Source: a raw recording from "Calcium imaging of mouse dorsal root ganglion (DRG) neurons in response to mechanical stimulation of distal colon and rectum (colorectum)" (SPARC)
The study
Mouse colorectum, spinal nerves and T12 to S1 dorsal root ganglia (DRGs) are kept alive together ex vivo in 32–34°C Krebs solution. The collection was made to characterise how colorectal sensory neurons respond to osmotic and inflammatory chemicals, and where they lie in thoracolumbar and lumbosacral DRGs. Mechanical tests (distension, mucosal shear) came first.

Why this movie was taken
It is one of many recordings, not chosen for what it shows, and may be uneventful. It films the T13 DRG of mouse 20200312 (female, 21.7 weeks, zymosan group). The stimulus, read from the file name, is fluid flow along the colorectal lining (20–30 ml/min in the record); onset times are not recorded. VGLUT2 neurons express the calcium sensor GCaMP6f; only a small share serve the colon. Widefield. Top: fluorescence as deposited, reduced in size. Bottom: same field, aligned, showing each spot's rise over baseline relative to its surroundings (black none, white 4%), lightly smoothed; it hides whole-field changes, and focus shifts, movement, debris or dust can light it up. 175 frames, listed as 0–34.8 s, are one in 12 of 2100, so brief events can be missed. Scale is not recorded; the record's pixel size and frame rate don't fit this file. "Lyr2" is unexplained, possibly a focal layer.

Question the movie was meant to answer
Do any neurons in this ganglion change their calcium signal during mucosal shear, and if so where and when?

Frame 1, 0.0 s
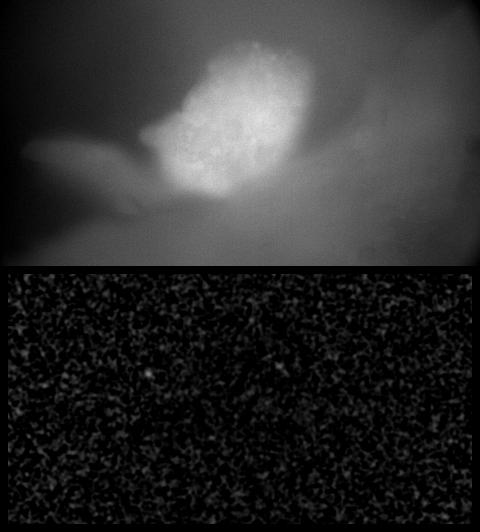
This T13 ganglion packs together the cell bodies of spinal sensory neurons. Each sends one branch to the periphery and another into the spinal cord, so spikes arising in the colon wall travel along the spinal nerves and reach the soma here. In other sensory neurons, a spike invading the soma opens voltage-gated calcium channels; the calcium binds GCaMP6f and raises its fluorescence until pumps and buffers clear it. Fluid flowing over the mucosa should deform endings in or near the lining, probably gating mechanosensitive channels, and the recording asks which somata hear from them. Few should, since most neurons here serve other targets. Zymosan may have sensitised some endings, but one recording cannot show that.

The ganglion appears to be at rest. Its dense VGLUT2 population gives a bright, mottled mass with few separable somata, because resting GCaMP and out-of-focus light overlap, while the dimmer strand joining it is probably nerve or root. Relative to baseline, almost nothing stands out. One faint spot lies just outside the ganglion's edge, so debris or movement is likelier than a neuron; a weaker one maps inside, near the opposite margin, and could be a soma with slightly raised calcium or noise. Whether flow has begun is unknown.

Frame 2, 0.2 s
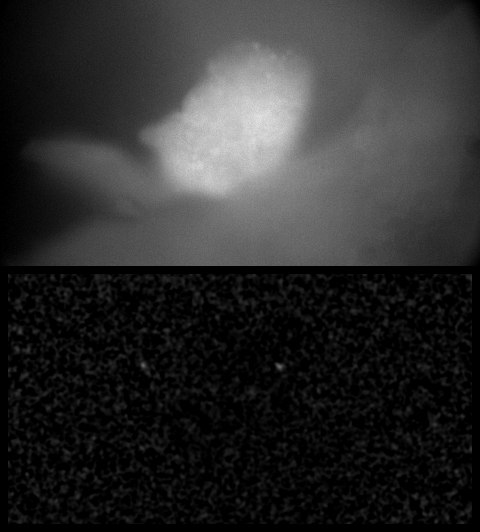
The ganglion remains largely quiet, but one small patch inside it may be a neuron with slightly raised somatic calcium. The weak spot near the margin opposite the nerve-like strand is still in the same place and now stands out a little more, so random noise is less likely than it first seemed. A soma that had fired shortly before would behave this way, because GCaMP6f fluorescence usually takes some hundreds of milliseconds to decay after calcium enters. A slight focus shift over a bright cell could look the same, and two samples show neither an onset nor a decay.

The spot outside the ganglion has moved a short way along the tissue edge. Cell bodies do not travel like that in 0.2 s, so this is almost certainly a particle drifting in the bath, as suspected. No other soma rises, so there is no sign yet of a group of afferents responding to shear.

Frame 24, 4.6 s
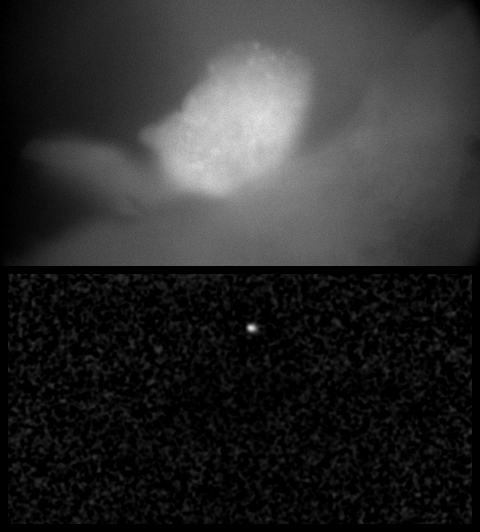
One neuron near the ganglion's free upper end has probably begun to fire. Its small, fixed spot is absent at 2.4 s, rises from 2.6 s to a first peak at 3.2 s, falls by about half by 3.8 s, and climbs to a second, slightly higher peak at 4.4 s, fading a little by 4.6 s. In the raw fluorescence the cell brightens by about 5% against its surroundings. Rising, partly decaying and rising again is what GCaMP6f would do if separate spikes or short bursts each let calcium into the soma and clearance lowered it between them. Focus or movement is less likely, because neighbouring bright cells do not flicker with it, and a drifting particle would not return to the same place.

The endings of this cell may be sensing flow in the colon, but with no known onset, spontaneous firing, perhaps favoured by zymosan, fits equally well. The earlier weak patch near the margin faded in place by 0.8–1.0 s, as a soma clearing calcium would, so it is now more likely to be a neuron, though its onset was not filmed. The rest of the ganglion stays quiet, so this is not a population response.

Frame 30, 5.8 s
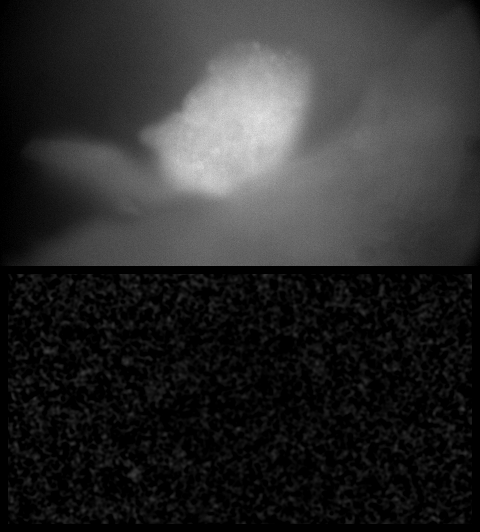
The active neuron near the ganglion's free end has probably stopped firing for now and is clearing its calcium. Its signal falls steadily from 4.6 s, is about half gone near 5.0 s and is lost in the noise by 5.8–6.0 s, without moving and with no new rise. With no further spikes to open calcium channels, buffers, pumps and mitochondria would lower free calcium, and GCaMP6f would dim as calcium leaves it. A return to baseline over a little more than a second matches spike-evoked transients in mouse DRG somata, which usually recover within 1–2 s (PMC6513768), and this strengthens the case for a real transient, although the listed times are uncertain. It suggests single spikes or short bursts rather than sustained firing, but does not tie them to flow.

No other soma joins in. The nerve-like strand has begun to shift slightly, from 5.4 s, while the ganglion stays put. The faint patch that appears with it at 5.4–5.6 s and fades by 5.8 s lies at the strand's lower edge, so tissue movement explains it better than neuronal calcium.

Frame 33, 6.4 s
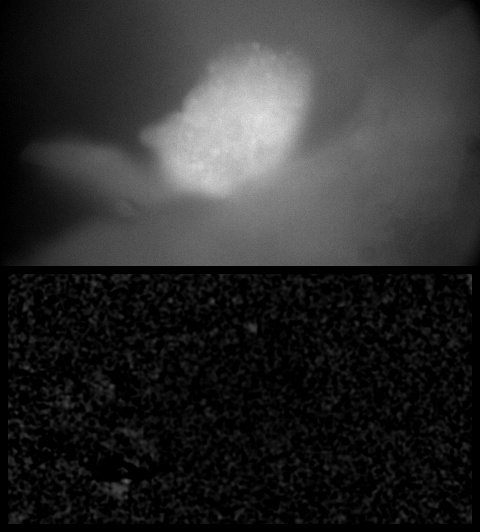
A neuron near the ganglion's free upper end may be starting another calcium rise. A small spot appears there only at 6.4 s, having been absent through 6.2 s, and it lies about where the earlier active soma was, so that cell has probably fired again after clearing its calcium. If so, it fires in intermittent spikes or short bursts, but the signal is weak and seen in one sample, and the strand beside the ganglion is moving, so a decay in place is needed to confirm it.

The nerve-like strand is now swinging the opposite way from its slight shift at 5.4–5.8 s, while the ganglion itself hardly moves. From 6.2 s its lower edge gives adjacent dark and bright bands, and a small nub there has shifted in the raw image. This supports the earlier reading of the patch there as movement rather than axonal calcium. Bath flow or a tug from the colon could move the strand, but neither is visible, so this does not date shear onset. No other soma clearly joins in.

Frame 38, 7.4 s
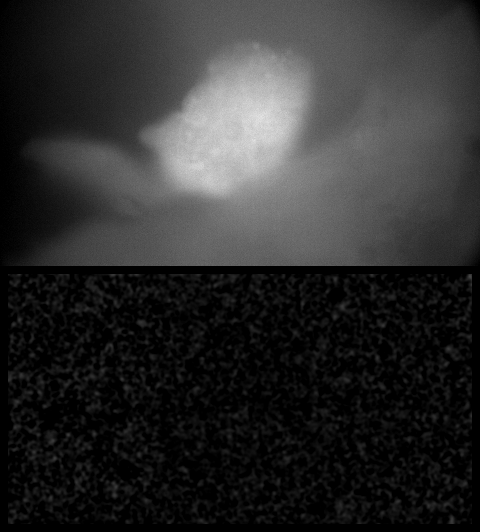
The neuron near the ganglion's free end has probably fired briefly again and cleared its calcium. Its spot stays in place, is clearest at 6.6 s, weakens by 6.8 s and is lost in the noise by 7.0 s. This is the decay the previous note asked for. The rise is smaller and shorter than the one at 4.6 s, so it probably reflects fewer spikes, perhaps only one.

The nerve-like strand shifts most at about 6.6–6.8 s and then springs back, its paired bright and dark bands fading by 7.4 s. A reversible displacement fits a brief tug or surge on an elastic nerve, not axonal calcium. Because it overlaps the somatic rise, movement could have contributed to that spot. However, the spot vanishes while the strand is still displaced, which favours calcium. The overlap does not show that the pull, or mucosal flow, drove the cell. No other soma joins in, and by 7.4 s the ganglion is quiet again.

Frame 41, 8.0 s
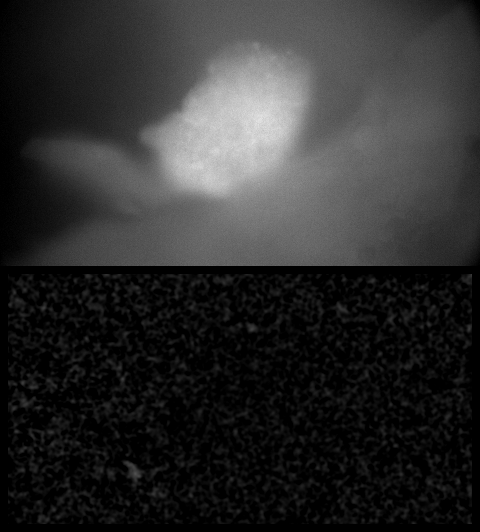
The neuron near the ganglion's free end is probably active again, about as weakly as at 6.6 s. A faint spot returns at its earlier position by 7.6 s, is clearest at 7.8 s and holds there at 8.0 s. It rises roughly twice as high as the noise in quiet parts of the ganglion, so chance is unlikely. A single spike or a few spaced ones could raise somatic calcium slightly like this as clearance works against each influx. It has not yet decayed, so this remains less secure than the transient at 4.4–4.6 s.

The nerve-like strand has not stopped at its rest position but is swinging past it to the other side, the side it briefly took at 5.4–5.8 s. That is why the patch at its lower edge, by the nub, emerges again at 7.8 s and strengthens at 8.0 s. An elastic nerve rebounding or being rocked back and forth would do this, and axonal calcium would not, though the source, perhaps flow or colon movement, is unseen. The ganglion itself barely moves, so tissue shift is a weak explanation for the somatic rise. No other soma joins in.

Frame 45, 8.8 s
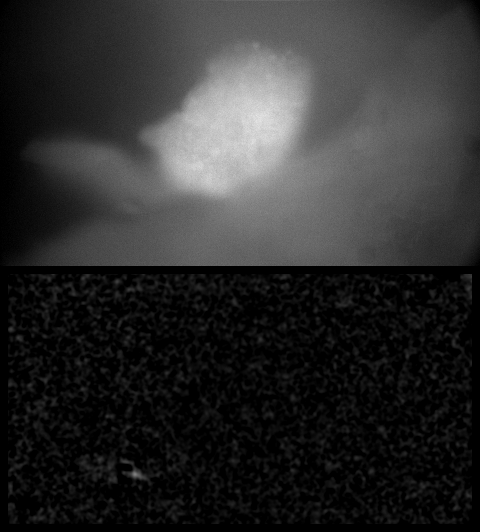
The neuron near the ganglion's free end has probably stopped firing again and cleared its small calcium load. Its faint spot weakens at 8.2 s and is lost in the noise from 8.4 s, without moving. The decay that the previous note lacked is now there, and the rise was about as large as the one at 6.6 s. It fades while the nerve-like strand is still well off its rest position, so tissue movement is a poorer explanation than a spike or two followed by calcium clearance.

The strand is at the far side of its return swing. Its free tip is displaced most at about 8.2 s and is back near rest by 8.6–8.8 s, while the nub nearer the ganglion lags and is still displaced, so the patch there sharpens into bright bands around a dark gap by 8.6 s and holds at 8.8 s. A bend passing along a flexible nerve would do this; axonal calcium would not shift the edge itself. No soma begins to fire at the height of this swing, so it does not excite a detectable group of neurons.

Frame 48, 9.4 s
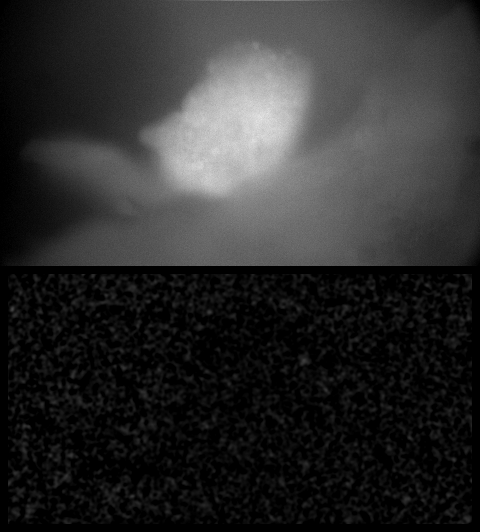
The nerve-like strand has returned from its swing to the other side, and no neuron clearly fires as it does so. The bands by its nub weaken at 9.0 s and are gone by 9.2 s, so the return is quicker than the build-up from 7.8 s. An elastic nerve released from a force would do this, and full recovery argues further against axonal calcium. This excursion was smaller at the nub than the opposite one at 6.8 s, so the strand is rocking about its rest position rather than being pulled twice the same way. A damped rebound from one disturbance or a repeating force, perhaps pulsing perfusion or gut movement, could do this, but neither is visible.

At 9.4 s a faint spot appears just inside the ganglion's margin opposite the strand, closer to the edge than the weak patch seen at the start and so probably a different cell. A soma there may be admitting a little calcium, but one sample straight after the strand's return cannot exclude noise or residual movement. The neuron near the free end shows no new rise.

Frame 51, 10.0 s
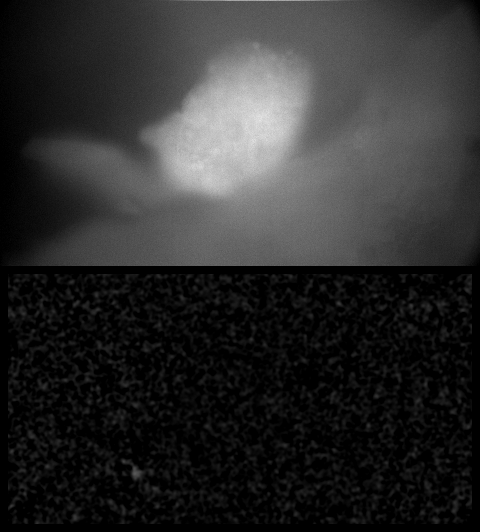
A second neuron, just inside the ganglion's margin opposite the nerve-like strand, has probably fired once or a few times and then cleared its calcium. Its spot, faint at 9.4 s, is strongest at 9.6 s, weaker at 9.8 s and gone by 10.0 s, without moving. This rise and decay make the noise suggested in the last note less likely. The strand is near rest when the spot peaks, and the margin itself does not shift with the spot, so movement is a poor explanation, although a small focus change at the bright margin could mimic a weak rise. The neuron near the free end stays quiet, so the two are not firing together as a group driven by shear would.

The strand is starting another swing toward the same side as at 8.2 s: its free tip is already displaced by 9.8 s, and the patch by its nub reappears at 10.0 s. This strengthens the idea of a repeating force, perhaps pulsed perfusion, but its source and any link to mucosal flow remain unseen.

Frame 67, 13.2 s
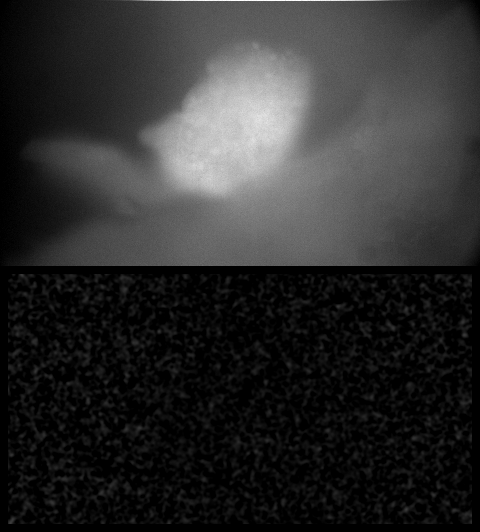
The nerve-like strand keeps rocking back and forth while the ganglion's neurons stay at rest. The displacement under way at 10.0 s persists at 10.6 s and has recovered by 11.0 s. The same curved edge beside the nub is back at 11.2–11.8 s and again at 12.4–13.0 s, and is gone by 13.2 s. The swings now recur about every 1.2 s, faster than the earlier ones, which were about 2 s or more apart. Propagating contractions are an unlikely cause, because in isolated mouse colon migrating complexes recur every 1–3 min, or about every 30 s when pellets are present (PMC4021129). Pulsed perfusion or some other disturbance of the bath or nerve is possible, but nothing here identifies it, and the listed times are uncertain.

Neither previously active soma shows a clear new rise, with at most a trace at the margin at 12.8 s, so the rocking does not reliably recruit them. A faint spot at 11.0–11.6 s lies just beyond the ganglion's free end, off the cell mass, so debris or movement is likelier than a neuron. If mucosal flow is running, it evokes no detectable group response here.

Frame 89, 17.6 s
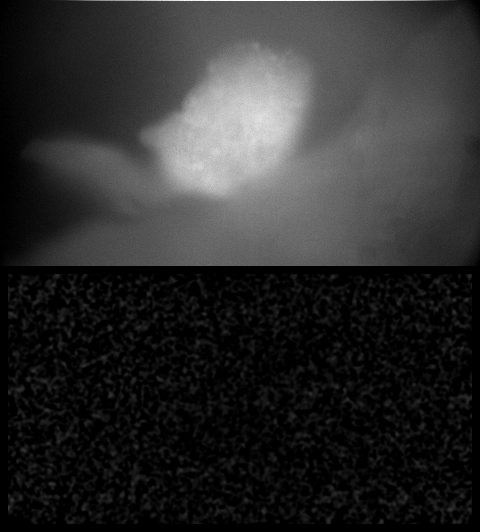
The ganglion stays mostly quiet, with at most two weak calcium rises. A small spot appears at 13.8–14.2 s among the lower cells, toward the nerve-like strand, and only a trace of it is left by 14.6 s. The neuron at the margin opposite the strand shows a similarly faint signal at its earlier position at 14.4–14.6 s. Either soma may have fired once or a few times and then cleared its calcium. Both rises barely exceed background, the marginal one is smeared along the ganglion's edge, and the strand is displaced again at 13.6–14.2 s, so movement could explain them. The neuron near the free end does not fire.

The strand has recovered by 14.6 s and then stays close to rest, with no further bright edge beside its nub, so whatever was rocking it has stopped or weakened. A stronger spot from 16.2 s shifts around the strand's far tip and is gone by 17.6 s; a drifting particle fits better than calcium. No group of afferents responds, and flow may not be running.

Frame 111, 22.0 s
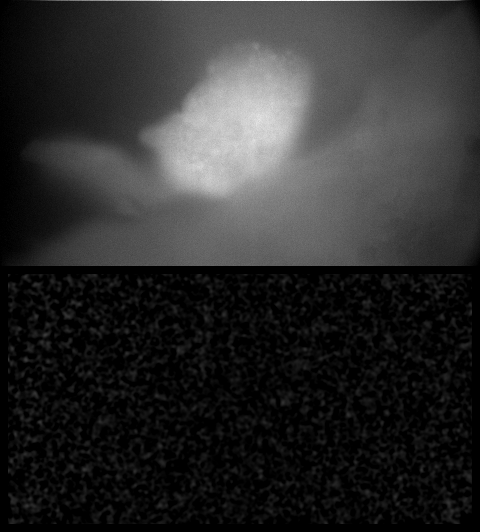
The ganglion shows no clear calcium response for most of these 4.4 s. The neuron near the free end, the one at the margin opposite the strand and the possible lower cell all stay within background noise throughout. Spike-evoked transients in mouse DRG somata usually take 1–2 s to return to baseline (PMC6513768), so a transient like those at 4.4 or 6.6 s would have spanned several samples and been caught; only spikes too weak to rise above the haze of the dense ganglion could be hidden.

In the last 0.4 s, from 21.6 s, a very faint spot begins to grow deeper in the ganglion than the marginal neuron. By 22.0 s it only just passes the noise, so it may be the start of a rise in another soma.

The nerve-like strand is largely still, with no bright edge at its nub, so whatever moved it has eased; whether that was perfusion, and whether mucosal flow is running, remains unknown. If flow is on, it is not producing a sustained response in the visible somata; a uniform change across the whole ganglion would not show in this measure.

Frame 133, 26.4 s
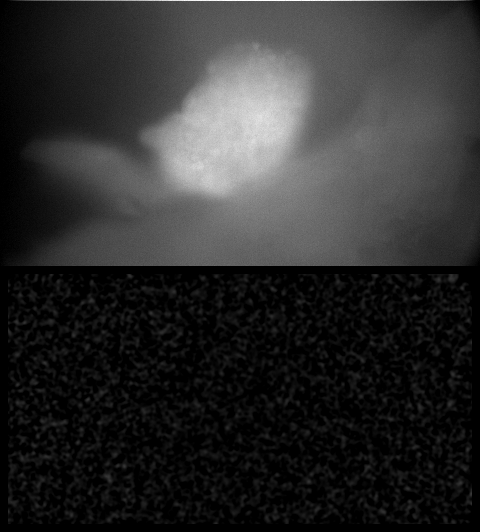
A third neuron, lying deeper in the ganglion than the marginal cell that rose at 9.6 s, has probably fired repeatedly, then stopped and cleared its calcium. Its spot, barely above noise at 22.0 s, climbs gradually to a peak at 24.0 s, declines through 25.6 s and is lost by 26.0–26.4 s, all in one place. A single spike should raise GCaMP6f quickly and let it recover within 1–2 s (PMC6513768). A climb of about 2 s and a total of about 4 s therefore fit a run of spikes better, although a slow, local focus change over a bright soma could look similar.

The neuron near the free end probably fired too. A spot returns at its position from 23.6 s, peaks at 24.4 s, dips at 25.0 s and peaks again at 25.4 s before fading by 25.8 s, which fits two separate spikes or short bursts. The strand stays still, making movement a poorer explanation for either.

The two cells are thus active together for about 2 s. Shared input from mucosal flow is possible, but their different time courses fit independent firing equally well. No wider group joins in.

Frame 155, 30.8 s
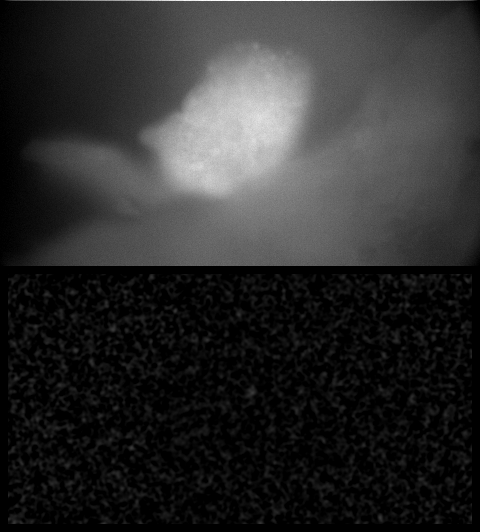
A further neuron, deep in the middle of the ganglion, has probably begun to fire at a low rate. Its spot emerges from about 28.2 s, is detectable by 29.0 s, reaches its highest level at 30.4 s and is only slightly weaker at 30.8 s, all in one place and apart from the cells that were active earlier. A single spike would raise GCaMP6f quickly and let it recover within 1–2 s (PMC6513768), so a climb of about 2 s suggests spikes adding calcium faster than it is cleared. The nerve-like strand shows no bright edge, so tugging is a poor explanation. A slow focus change over a bright soma is still possible, because the rise is small and gradual.

The neurons near the free end and at the margin opposite the strand, and the deeper one active at 22–26 s, show no clear rise, so the active cells have mostly taken turns. Scattered firing like this fits spontaneous activity at least as well as a shared drive from mucosal shear, whose onset remains unknown.

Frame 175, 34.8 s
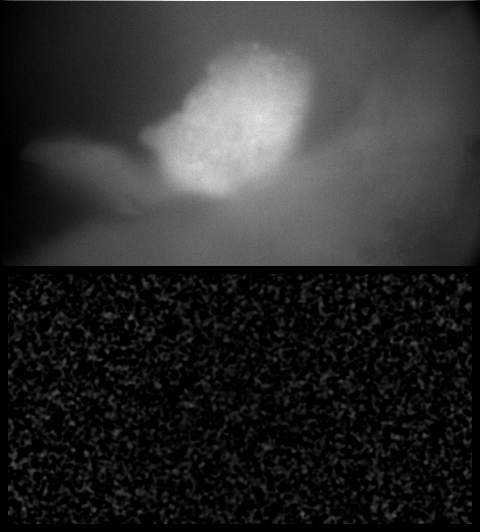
The mid-ganglion neuron has probably kept firing at a low rate. Its weak spot holds in place at a nearly steady level from 30.8 through 34.2 s. A single spike-evoked transient usually recovers within 1–2 s in these somata (PMC6513768), so repeated spikes probably kept admitting calcium as fast as it was cleared. A slow focus change over a bright soma remains possible, since the rise is small and steady. A second, fainter spot just beside it, toward the lower cells, appears at 32.4–33.0 and 33.6–34.2 s and could be a neighbouring soma. At 34.8 s these spots are lost, but noise is higher across the whole field, so firing may not have stopped.

The neuron near the free end gives one more small rise at 33.8–34.0 s, in its usual place, after a trace at 31.4–31.6 s. A different faint spot at 31.4 and 32.8 s lies nearer the ganglion's margin than that cell, where slight edge movement is likelier. The nerve-like strand stays still.

Overall, a few scattered somata were probably active, at different times and for different durations. A slowly adapting afferent sensing flow could discharge like the middle cell, but without an onset time, spontaneous firing fits as well.

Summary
The T13 ganglion holds sensory somata whose peripheral branches carry spikes in from the body, and a spike invading the soma would admit calcium and brighten GCaMP6f. Most of the ganglion stayed quiet. A neuron near the free end gave the clearest rise, with peaks at 3.2 and 4.4 s, decayed by 5.8–6.0 s, and probably fired weakly again at 6.4–6.8, 7.6–8.2, 23.6–25.6 and 33.8–34.0 s. A neuron just inside the margin opposite the nerve-like strand was probably active at 9.4–9.8 s, with doubtful traces at 12.8–14.6 s. A different, deeper neuron rose slowly and fell between 22.0 and 25.6 s. A mid-ganglion neuron rose slowly from about 28.2 s and stayed up to about 34.2 s. The weak patch at 0.0 s, which faded in place by 0.8–1.0 s, is probably a fifth cell. From 5.4 to about 14 s the strand rocked to both sides of its rest position, its swings quickening from more than 2 s to about 1.2 s apart, then was largely still.

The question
Partly. A few neurons probably changed their calcium while this recording was made, but it cannot show that mucosal shear caused it. The best evidence is the free-end neuron at 2.6–5.6 s, which rises about 5% above its surroundings and decays in place. The marginal, deeper and middle neurons rise only about 1–2%, below the 3% that marked a spike-evoked transient in earlier work with this kind of preparation (PMC6513768), and focus changes remain possible for the two slow ones. No group responded together. In other recordings of this ganglion, the free-end cell also rises during distension and the marginal one during both distension and shear, while several lower cells that are strongly active there stay silent here. So the activity seen is not specific to this stimulus. Few shear responses would be expected: mucosal afferents make up only about 4% of mechanosensitive afferents in the mouse splanchnic nerves, whose cell bodies lie in thoracolumbar ganglia (PMC6288476). Flow onset is unknown, so spontaneous firing fits equally well, and a whole-ganglion change or weak single spikes could have been missed.

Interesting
1. The active somata had different time courses: brief, repeated rises near the free end and at the margin, and slow rises lasting about 4–6 s deeper in. This could reflect different afferent classes, different chance spike patterns, or focus drift for the slow ones. Confidence is low. Repeated flow steps with recorded onsets, using all 2100 frames, would show whether each pattern recurs.

2. Firing was scattered and mostly taken in turns, which could be spontaneous activity, possibly raised by zymosan. Mucosal afferents are generally silent at rest (PMC6288476), so cells firing without flow would more likely be another class or serve another organ. Confidence is low to moderate. Recordings without flow, in zymosan and control mice, would compare its rate; blocking conduction in the spinal nerve would show whether spikes arise in the periphery or in the ganglion.

3. The strand rocked repeatedly without clearly recruiting neurons. I am confident of the movement but not of its source. The other shear recording of this ganglion shows no such rocking, so it is not a regular sign of flow; a bath disturbance, a pump starting or colon movement are all guesses. Filming the colon while logging the pump would separate these and show whether tugging ever excites afferents.

